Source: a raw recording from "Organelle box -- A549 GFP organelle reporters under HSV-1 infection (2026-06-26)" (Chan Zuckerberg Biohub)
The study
Live A549 human lung adenocarcinoma cells, each well carrying one GFP-tagged organelle marker, are left uninfected or infected with mCherry-tagged herpes simplex virus 1 (HSV-1) at MOI 3 and imaged on a spinning-disk confocal.

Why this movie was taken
It is one of 32 infected fields (wells B2, C2) with this marker, alongside 9 uninfected fields (well A2), in a collection covering six markers. Nobody chose it for what it shows. Top left: GFP-tagged H2BC21, a chromatin marker (maximum projection, which may not span the cells' whole depth). Top right: label-free phase reconstructed from brightfield, one plane. Bottom left: viral mCherry, which fills infected cells, one plane. Bottom right: Hoechst (DNA), one plane. Seven frames, at 0, 3, 6, 9, 12, 15 and 18 h after virus was added; 0.352 µm per pixel. Fluorescence is reduced in size, at fixed contrast with gamma 0.7; the brightest parts can saturate. Bleaching, drift and focus are uncorrected. Cells can move, divide or detach unseen between frames, and fields of one well may overlap.

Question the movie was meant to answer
None is stated for this field; it lets one ask whether, when and in which cells the chromatin marker, DNA stain, viral signal and cell shape change after virus is added.

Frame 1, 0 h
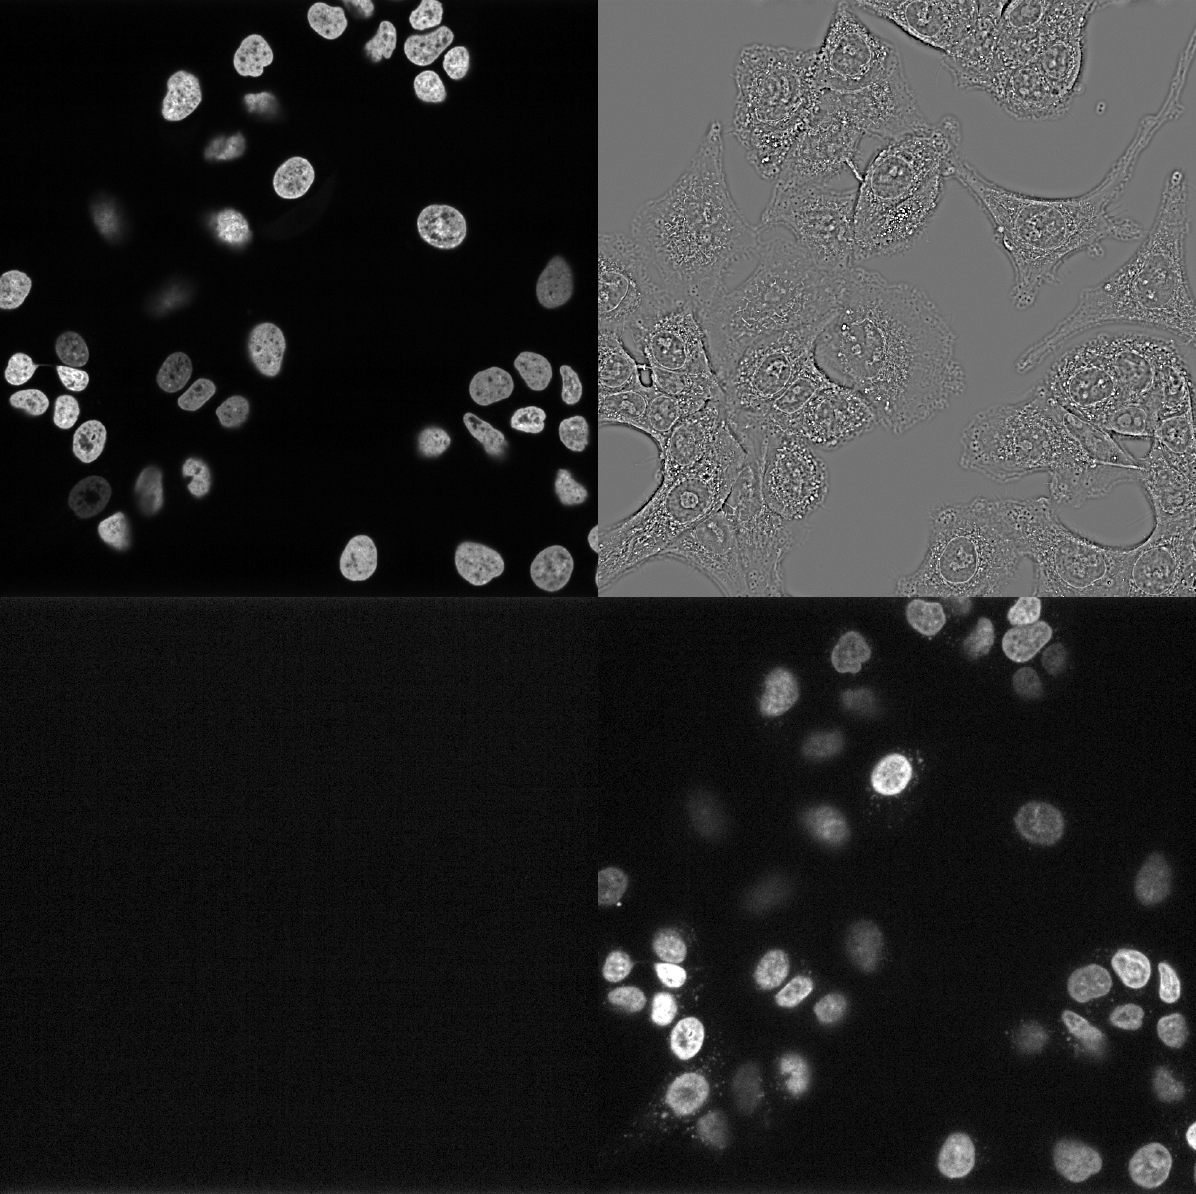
These are A549 lung adenocarcinoma cells at the moment HSV-1 is added, and they still look like uninfected, adherent epithelial cells. GFP-tagged H2BC21 is built into nucleosomes, so it shows how chromatin is packed, while Hoechst reports the DNA itself. The two agree here: interphase nuclei are oval, with mottled chromatin filling the nucleus except for dark holes, which are probably nucleoli, since phase shows matching bodies inside many nuclei. The cells spread in flat islands with granular cytoplasm, and a few extend long processes. H2B brightness differs between cells, probably through unequal expression, though blurred nuclei also lie out of focus. In the crowded cluster, a fine H2B- and Hoechst-positive thread links two nuclei, probably a chromatin bridge left by a faulty division, as is common in cancer cells.

From other work, HSV-1 delivers its genome through nuclear pores, expresses genes in immediate-early, early and late waves, and builds replication compartments that push host chromatin toward the nuclear edge, while cells often round up. The viral mCherry is at background everywhere, as expected before viral genes have been expressed, so it cannot yet tell which cells have taken up virus. At MOI 3, random (Poisson) uptake would leave about 5% uninfected. This frame is the baseline for each nucleus.

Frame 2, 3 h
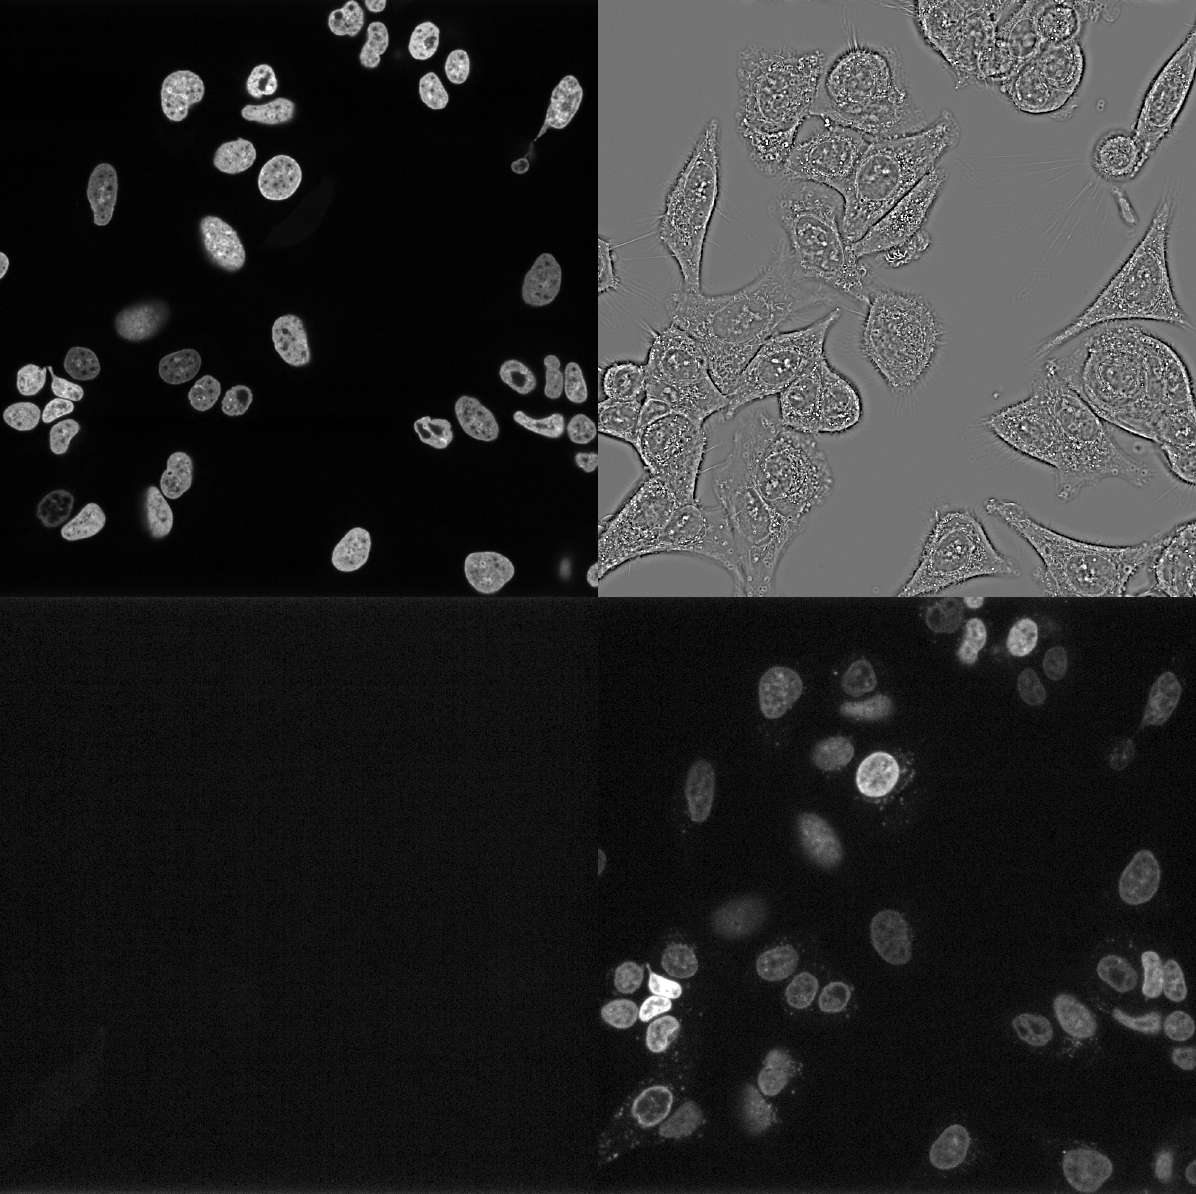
Many cells are pulling in their edges and losing spread area, while the first nuclei begin to reorganize. Cell-covered area falls from about 67 to 57% of the field. The broad cell beside the central cluster has shrunk to a compact body, and straight retraction fibres mark adhesions its neighbours left behind. The long-processed cell has probably drawn into its process; its likely nucleus now trails an H2B- and Hoechst-positive thread to a small hollow body in a rounded portion. Actomyosin contraction with weakening adhesion would explain the shape changes. Infection is the likelier cause, because cells in three uninfected fields spread further over the same interval; a difference in how virus was added is not excluded.

Several nuclei, including one in the central trio and two in the right-hand cluster, now have large cavities lacking both H2B and Hoechst, unlike uninfected nuclei at this time. These may be early replication compartments displacing chromatin; in other cells small compartments form by 2 h and enlarge around 4 h (PMC6832731). Enlarged or merged nucleoli could look similar, and sharper focus also reveals more holes. Viral mCherry barely exceeds background in one elongated lower-left cell, apparently the one whose dim nucleus is now a perforated shell, hinting at viral expression. The earlier chromatin bridge has shortened or broken, leaving pointed nuclear tails.

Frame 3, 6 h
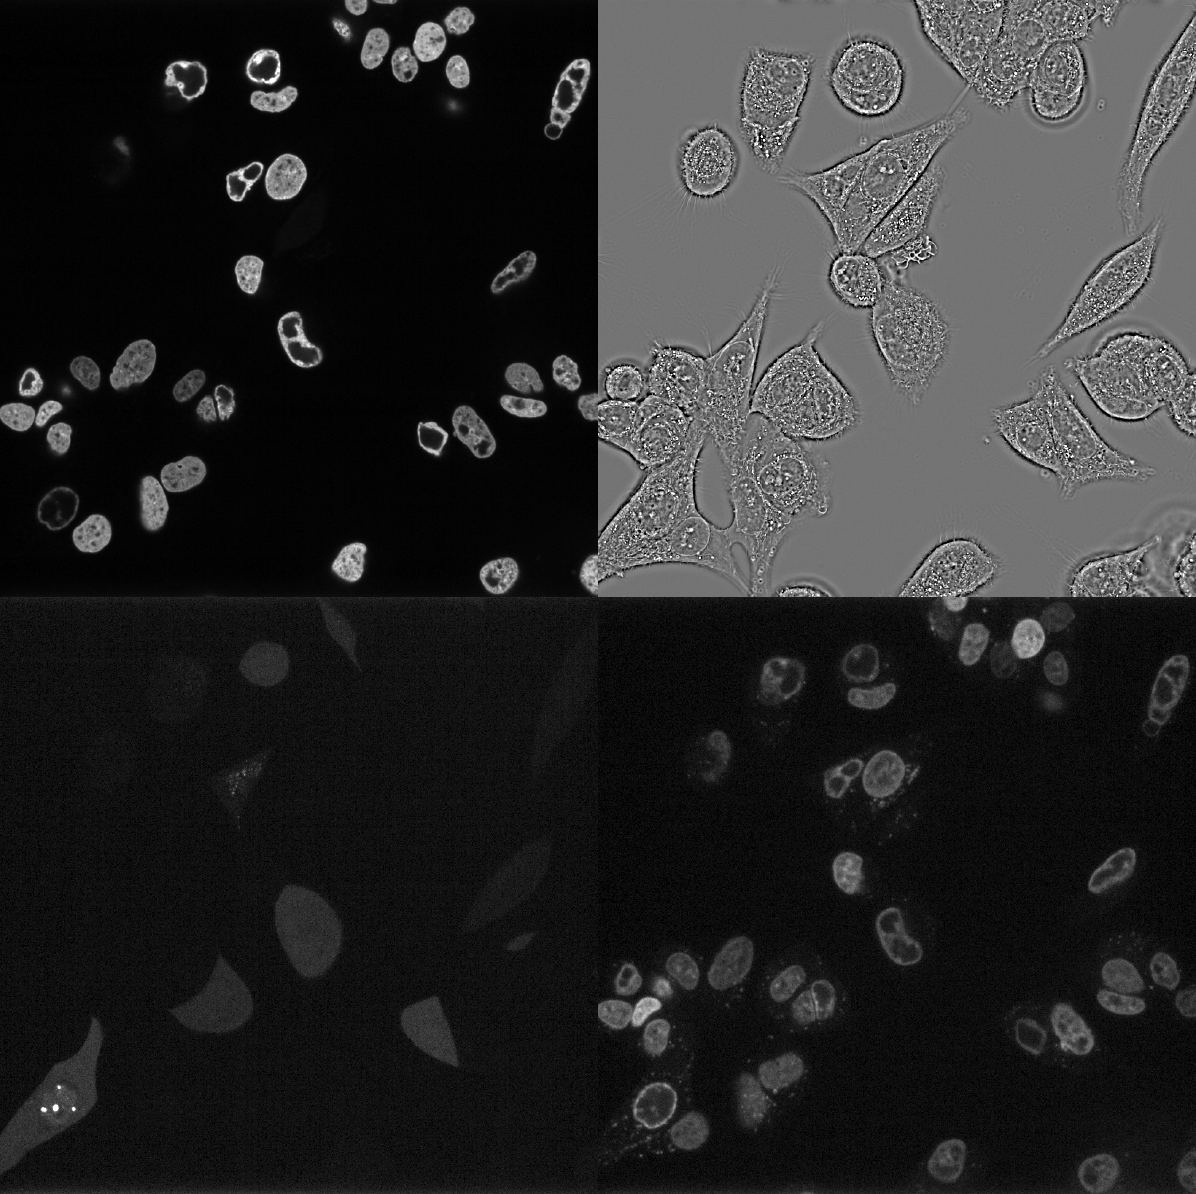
Infection has moved into visible viral gene expression, and in the same cells the virus is taking over the nuclear interior. Viral mCherry now ranges from barely detectable to clear in roughly ten cells, and most of those I can match have H2B and Hoechst swept into a thin rim around one or two large cavities. The cells with 3 h cavities in the central trio and the right-hand pair are among them, which supports reading those cavities as early replication compartments. The other right-cluster cavity is no longer visible: the nuclei there are filled apart from small holes, so it may have been a nucleolus or an infolded nucleus. Weak Hoechst inside does not rule out viral DNA, which is probably far less dense than chromatin.

The lower-left cell, first to show mCherry, leads: bright foci sit within or against its chromatin shell, probably viral protein concentrating there. Neighbours with mottled nuclei lack signal, so onset is staggered or some escaped infection.

The long-processed cell has drawn its small hollow body up against its main nucleus, also hollow now. Several cells have rounded, including one in the centre with filled chromatin and no clear mCherry, so rounding alone does not mark advanced infection.

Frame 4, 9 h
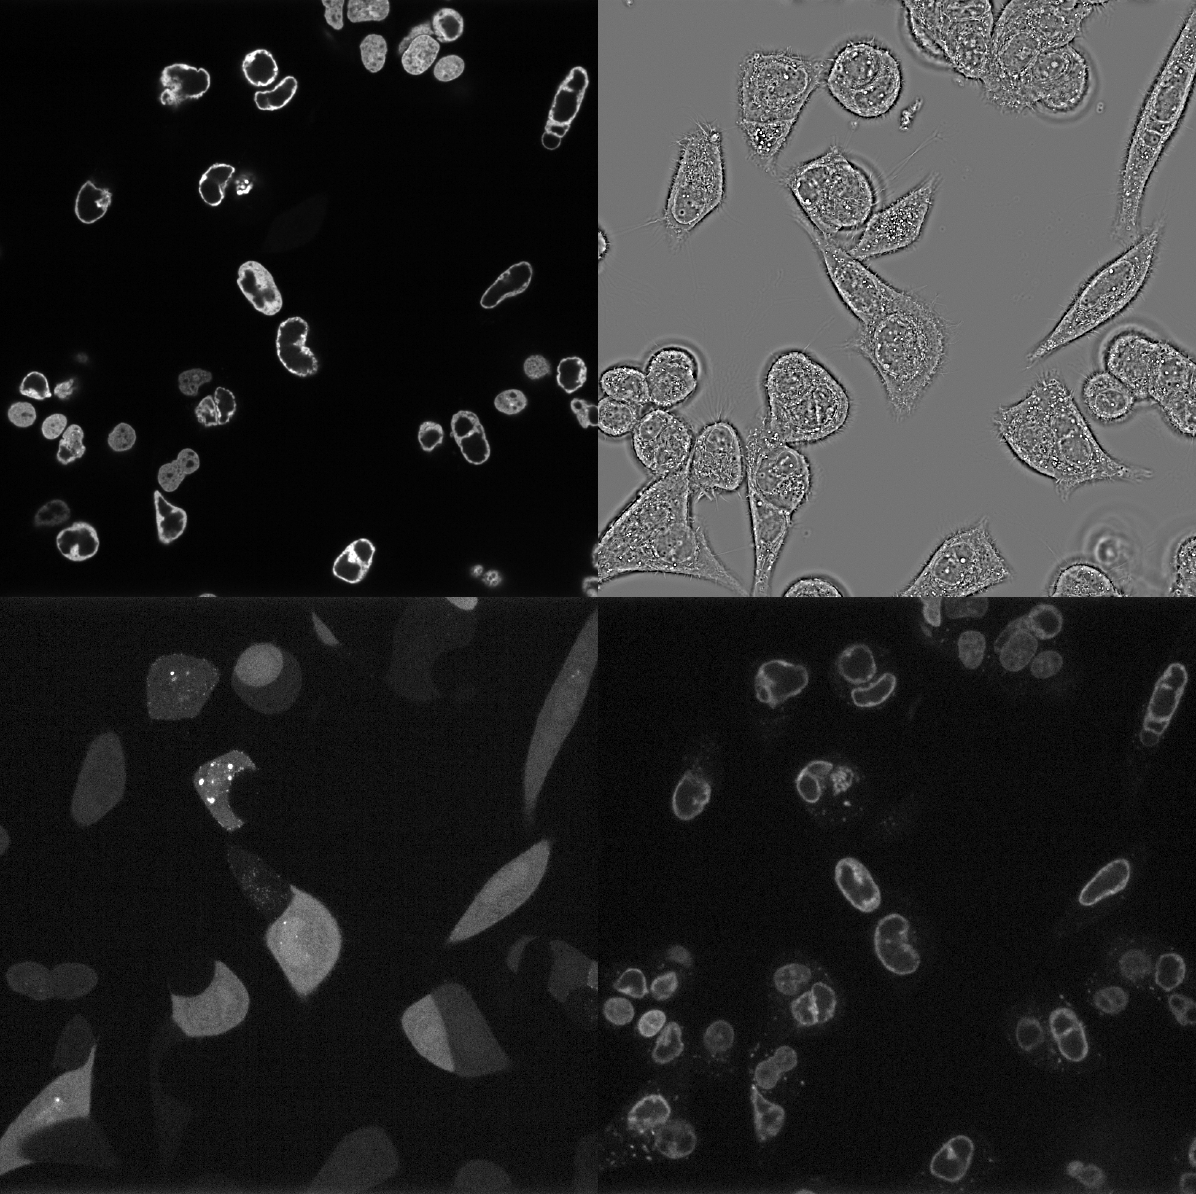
Visible viral expression has extended from about ten cells to roughly twice that, and viral takeover of the nucleus now dominates. Early expressers have brighter mCherry, while several nuclei that were mottled at 6 h, including the first expresser's neighbour and the lower-central cell, now have H2B and Hoechst pressed into rims or bridges around cavities. This fits growing replication compartments and staggered onset at MOI 3, with no need for secondary spread. The first expresser's own shell has shrunk and buckled.

The central cell that was rounded with filled chromatin has respread while its nucleus opened and faint, punctate mCherry appeared. The isolated upper-left cell, a ball at 6 h, has also flattened, with a hollow nucleus. Rounding was therefore reversible and not a terminal infection step. mCherry foci also brighten in the upper-left cells, but fewer remain in the first expresser, so they may be transient or have left the plane.

Beside one foci-bearing cell, an mCherry-negative neighbour has rounded, and its large nucleus is apparently now small chromatin clumps holding only about a fifth of its earlier H2B signal. Apoptosis or abnormal mitosis could do this, with some chromatin perhaps outside the imaged depth. Many crowded cells at lower left also round up, but several keep filled nuclei with little or no mCherry.

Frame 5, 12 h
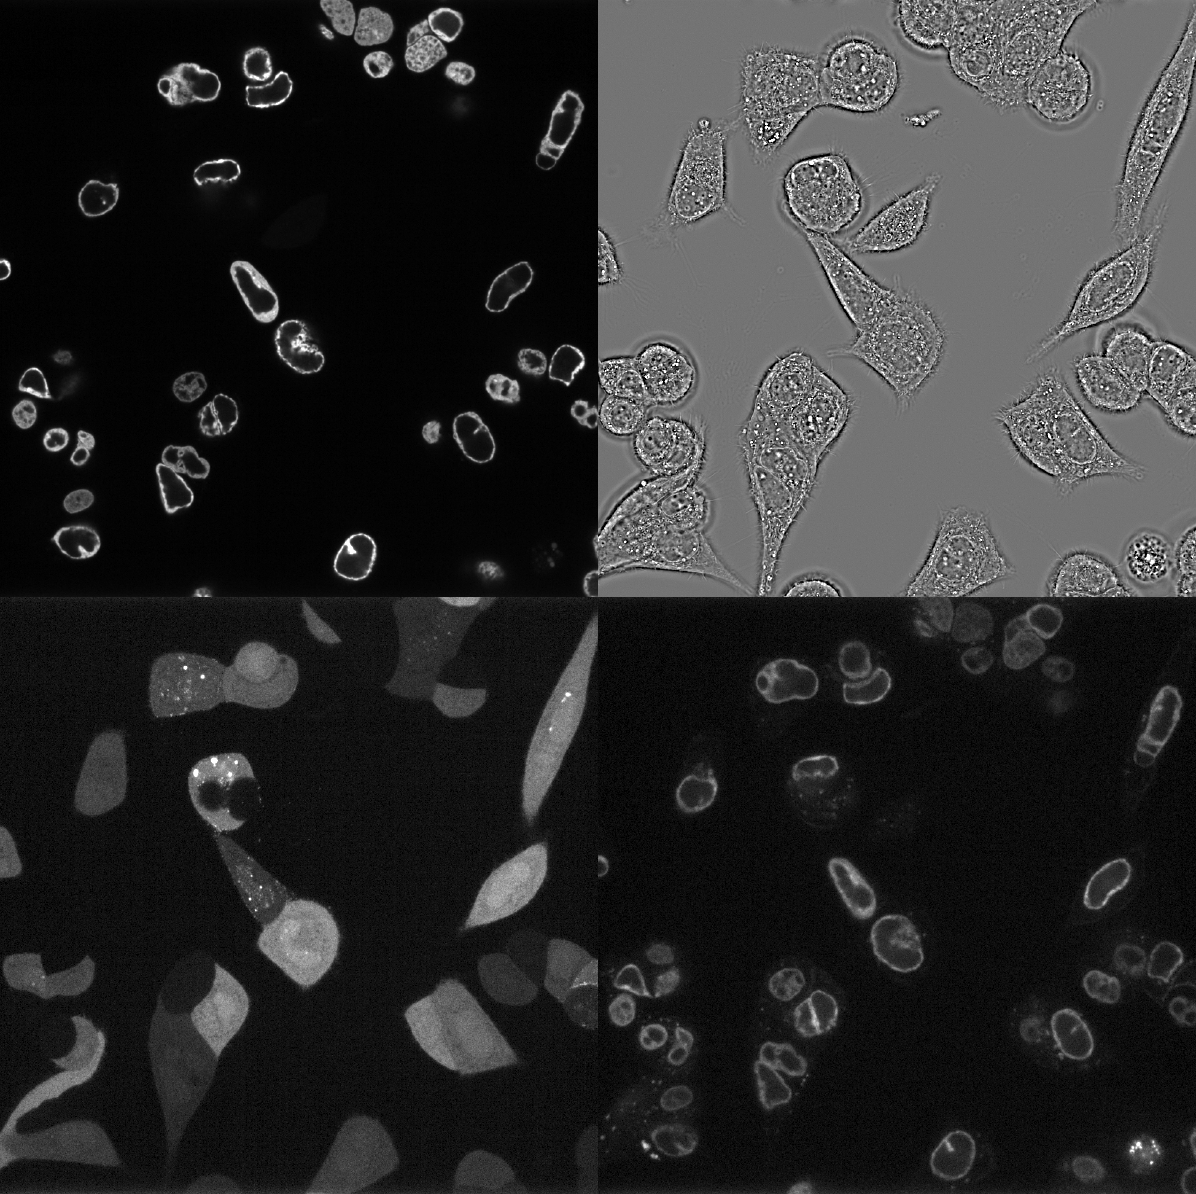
Late infection is unifying viral compartments in some nuclei, while in others the nucleus is already shrinking or lost. The central respread cell and the dimmer cell of the right-hand pair have lost all but a spur of the chromatin partition visible at 9 h. One large cavity remains, lined by H2B and Hoechst, as expected if compartments merged, as they do in other HSV-1 work (PMC8123221). That second cell's mCherry now nearly matches its partner's, consistent with staggered onset converging; the partner's hollow nucleus has instead contracted to about 40 µm², from about 100 at 6 h. The first expresser has no recognizable nucleus in H2B or Hoechst, yet its cytoplasm stays attached and mCherry-bright, drawn into a band around an mCherry-free neighbour with filled chromatin. That favours nuclear collapse in an advanced infection.

Signal rises in the top cluster and the lower-central cells, where secondary spread is becoming possible. mCherry is enriched over the nucleus of the right-hand spindle cell. A nearly mCherry-negative cell at lower centre keeps mottled chromatin, so nuclear opening still broadly tracks viral expression.

The cell with clumped chromatin shows no nucleus in the imaged depth. Its foci-bearing neighbour, now rounded, curves around two mCherry-free bodies, perhaps an unsuccessful division or engulfed remains. At lower right, a granular body with speckled Hoechst and little H2B is probably a dead cell.

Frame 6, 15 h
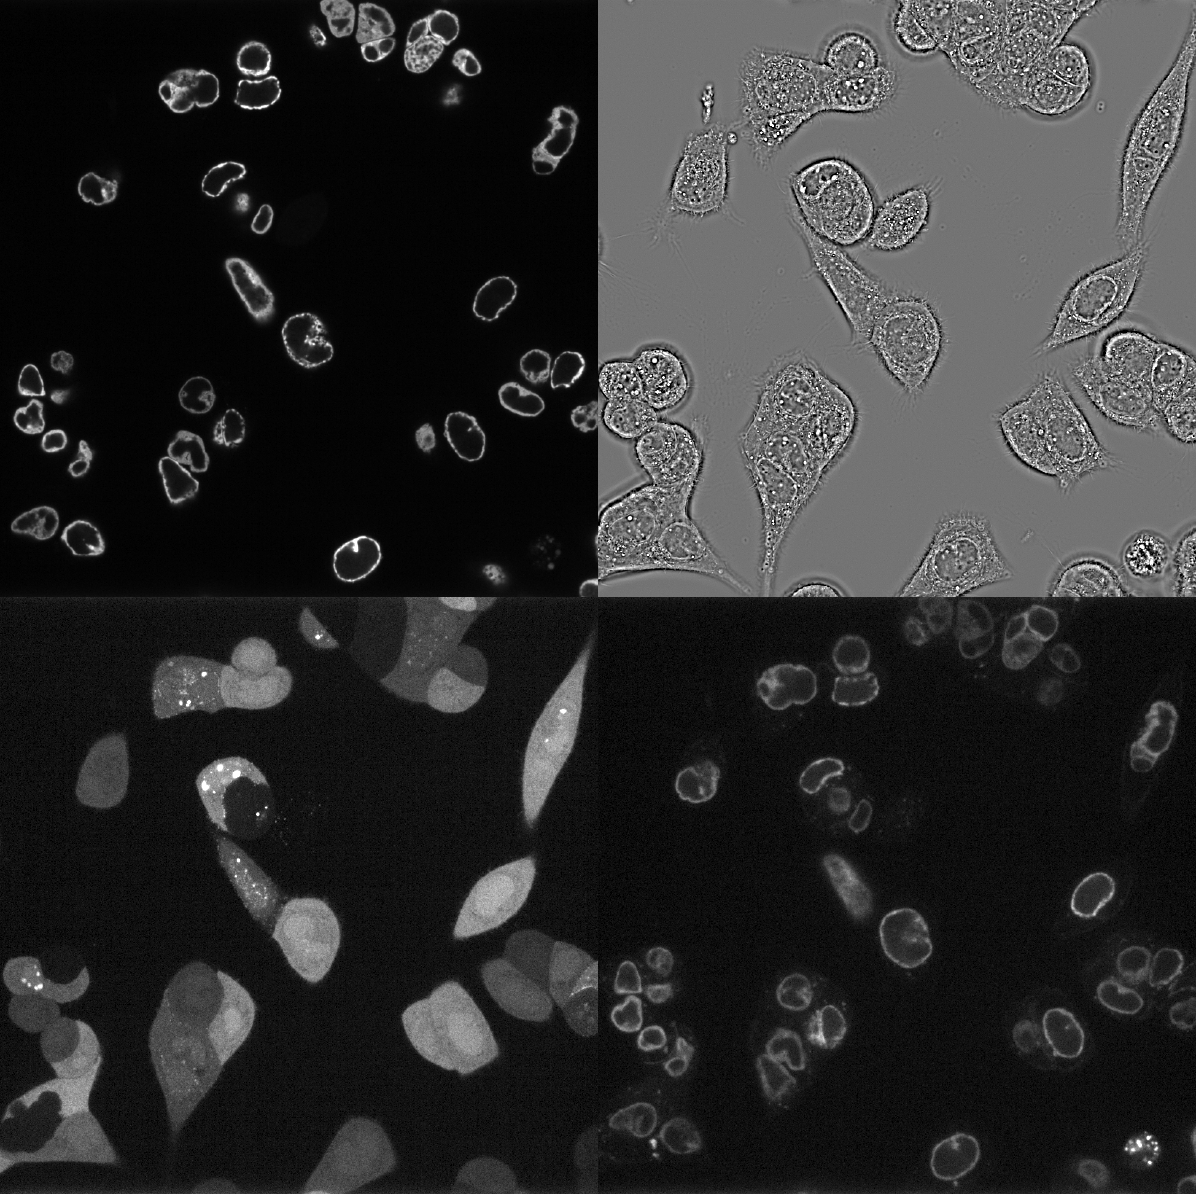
The last slow cells are being drawn into infection while early expressers refine their viral nuclei. The lower-central holdout now shows weak mCherry, and its formerly mottled chromatin is collected into a rim and clump around a cavity; a right-cluster nucleus has also opened as its mCherry rose. This may be delayed first infection or virus released by neighbours. The lower-left cell lying against the nucleus-less first expresser shows at most a trace of mCherry, yet its nucleus has roughly doubled in projected area and its chromatin has drawn back to a rim with strands around cavities. Displacement there apparently runs ahead of the reporter.

In advanced nuclei, the H2B rim is thin and beaded. In other HSV-1 work, capsid-sized gaps open in marginalized chromatin and often contain capsids (PMC5378911); capsids are not resolved here. mCherry is also nuclear-enriched in the right-hand pair's later expresser, but not in its partner, whose nucleus stays small. Cytoplasmic foci multiply in several cells.

The foci-bearing cell now wraps around one large mCherry-poor body holding an H2B-positive clump and a small hollow nucleus. A failed mitosis that left micronuclei would explain this; engulfment remains possible.

